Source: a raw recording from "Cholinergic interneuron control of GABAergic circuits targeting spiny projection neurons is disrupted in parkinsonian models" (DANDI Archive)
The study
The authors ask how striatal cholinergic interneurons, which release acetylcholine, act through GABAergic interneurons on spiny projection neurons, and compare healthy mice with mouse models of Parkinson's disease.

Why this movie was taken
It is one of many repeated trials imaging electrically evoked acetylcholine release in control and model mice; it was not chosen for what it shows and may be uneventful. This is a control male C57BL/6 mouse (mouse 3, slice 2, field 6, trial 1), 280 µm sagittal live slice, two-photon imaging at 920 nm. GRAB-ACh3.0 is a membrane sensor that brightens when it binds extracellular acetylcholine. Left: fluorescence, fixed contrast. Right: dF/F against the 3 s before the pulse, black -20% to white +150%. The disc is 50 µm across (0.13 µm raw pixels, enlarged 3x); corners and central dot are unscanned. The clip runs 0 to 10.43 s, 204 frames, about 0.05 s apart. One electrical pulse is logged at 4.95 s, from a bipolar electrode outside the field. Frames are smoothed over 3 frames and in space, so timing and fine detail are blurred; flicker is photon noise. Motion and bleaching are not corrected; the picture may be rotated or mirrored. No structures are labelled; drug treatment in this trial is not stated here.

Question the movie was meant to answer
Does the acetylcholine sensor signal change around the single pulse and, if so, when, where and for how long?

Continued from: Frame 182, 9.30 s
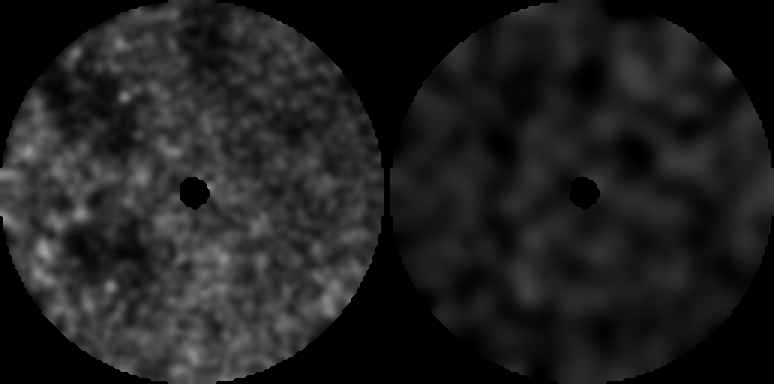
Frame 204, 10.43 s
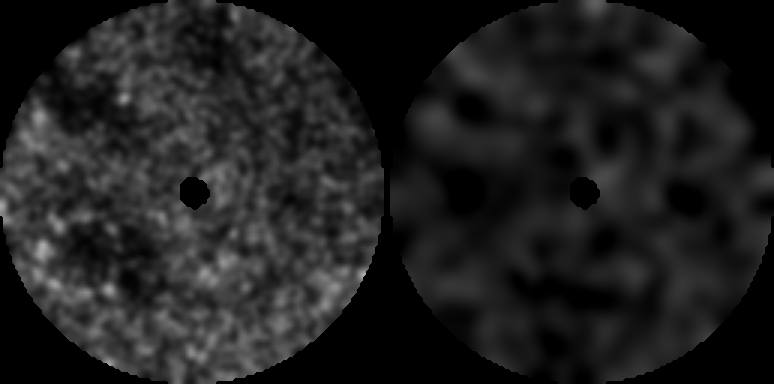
The striatal neuropil stays at its resting acetylcholine signal to the end of the trial, with no second release, rebound or lasting undershoot. The field average ends about 3% below the pre-pulse baseline, a slow drift that slight bleaching would explain. The stronger patches at 10.43 s, including a dark band between the centre and the field's edge, are absent at 10.22 s; the last frame probably has fewer neighbours to smooth with, so its extra contrast is no sign of new release.

The sensor therefore changed once: it rose with the pulse throughout the neuropil, weakly in the sensor-poor gaps, peaked within about 0.1 s at roughly 90% dF/F in most neuropil, and was back near baseline by 0.6-0.8 s. One brief release, cleared by diffusion and acetylcholinesterase, explains this best. The bright points around the lower gap hardly responded, so they probably lie inside a cell body, out of reach of released acetylcholine. The pulse probably excited cholinergic axons directly, but it would also excite glutamatergic fibres that could recruit cholinergic interneurons, and this trial cannot separate the two. Nor can it show whether GABAergic interneurons responded.

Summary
Cholinergic interneurons spread acetylcholine through the striatum from widely branching axons, and diffusion and acetylcholinesterase quickly clear it. GRAB-ACh3.0 in the neuropil membranes reports what lies outside the cells. From 0 to 4.83 s the tissue rested: only noise-like flicker and a slow fall of about 5%, probably bleaching. Around the 4.95 s pulse, the neuropil brightened almost everywhere within two or three frames, reaching roughly 90% dF/F by 4.98-5.04 s. The outer tissue lagged the centre by up to a frame, too soon for diffusion across the field. The same centre-first order appears in three other control trials, so axon sites throughout probably released together and scan timing explains the lag. The response was falling everywhere by 5.09 s, had roughly halved by 5.14-5.19 s, was about 0-15% at 5.55 s and near baseline by 5.75 s. Diffusion, breakdown and sensor unbinding probably shaped that decay. The sensor-poor gaps, probably cell bodies, responded weakly. Bright points bordering the lower gap hardly responded, so they are probably trapped sensor or autofluorescence inside a cell. Until 10.43 s there was no second release, rebound or lasting undershoot beyond the slow drift.

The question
Yes: the acetylcholine signal rises once, with the pulse, throughout the neuropil and weakly in the sensor-poor gaps. It is first seen at 4.88 s, is clear at 4.93 s, peaks around 4.98-5.04 s, and stays detectable for about 0.6-0.8 s (5.14 and 5.55 s show the fall). The movie answers when, where and how long clearly at this scale, but only partly in detail. Smoothing explains the apparent lead over the pulse and prevents an exact latency, and individual release sites are unresolved. Spontaneous field-wide rises can occur: one of about 10% precedes the pulse in another trial from this mouse. But none above about 3% occurs here, and three other control trials also respond at the pulse time, so coincidence is very unlikely. This trial cannot separate direct from glutamate-driven release or show what GABAergic interneurons did.

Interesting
1. The response halved about every 0.17 s (time constant about 0.24 s), with no clear slow tail; a residual of 1-2% until about 6.1 s cannot be told from drift. In other striatal slices, an acetylcholinesterase-inhibiting drug prolongs the signal this sensor gives to a single pulse (PMC13449880), so clearance can shape it, but sensor unbinding may still set the fastest decay. Confidence: high that decay is fast, low about what limits it here. Test: inhibit acetylcholinesterase in this preparation, and measure sensor off-kinetics separately.

2. Neuropil with dim and bright resting fluorescence reached similar dF/F. Release sites may be dense enough to expose most membranes similarly; sensor saturation could also even out differences. Confidence: moderate for the pattern, low for the cause. Test: average unsmoothed trials, vary pulse strength, and compare with the maximum response to applied acetylcholine.

3. No lasting field-wide undershoot followed, although cholinergic interneurons in slices can pause for over half a second after even one synaptically driven spike (PMC12187130). Firing may have changed little, or ambient acetylcholine may contribute too little signal to a sensor that needs about 2 µM for a half-maximal response (PMC13174615). Confidence: moderate that no large undershoot occurred; one of a percent or two could be hidden. Test: record interneuron firing during imaging, and measure how far baseline falls when tetrodotoxin blocks firing or a muscarinic antagonist blocks the sensor.

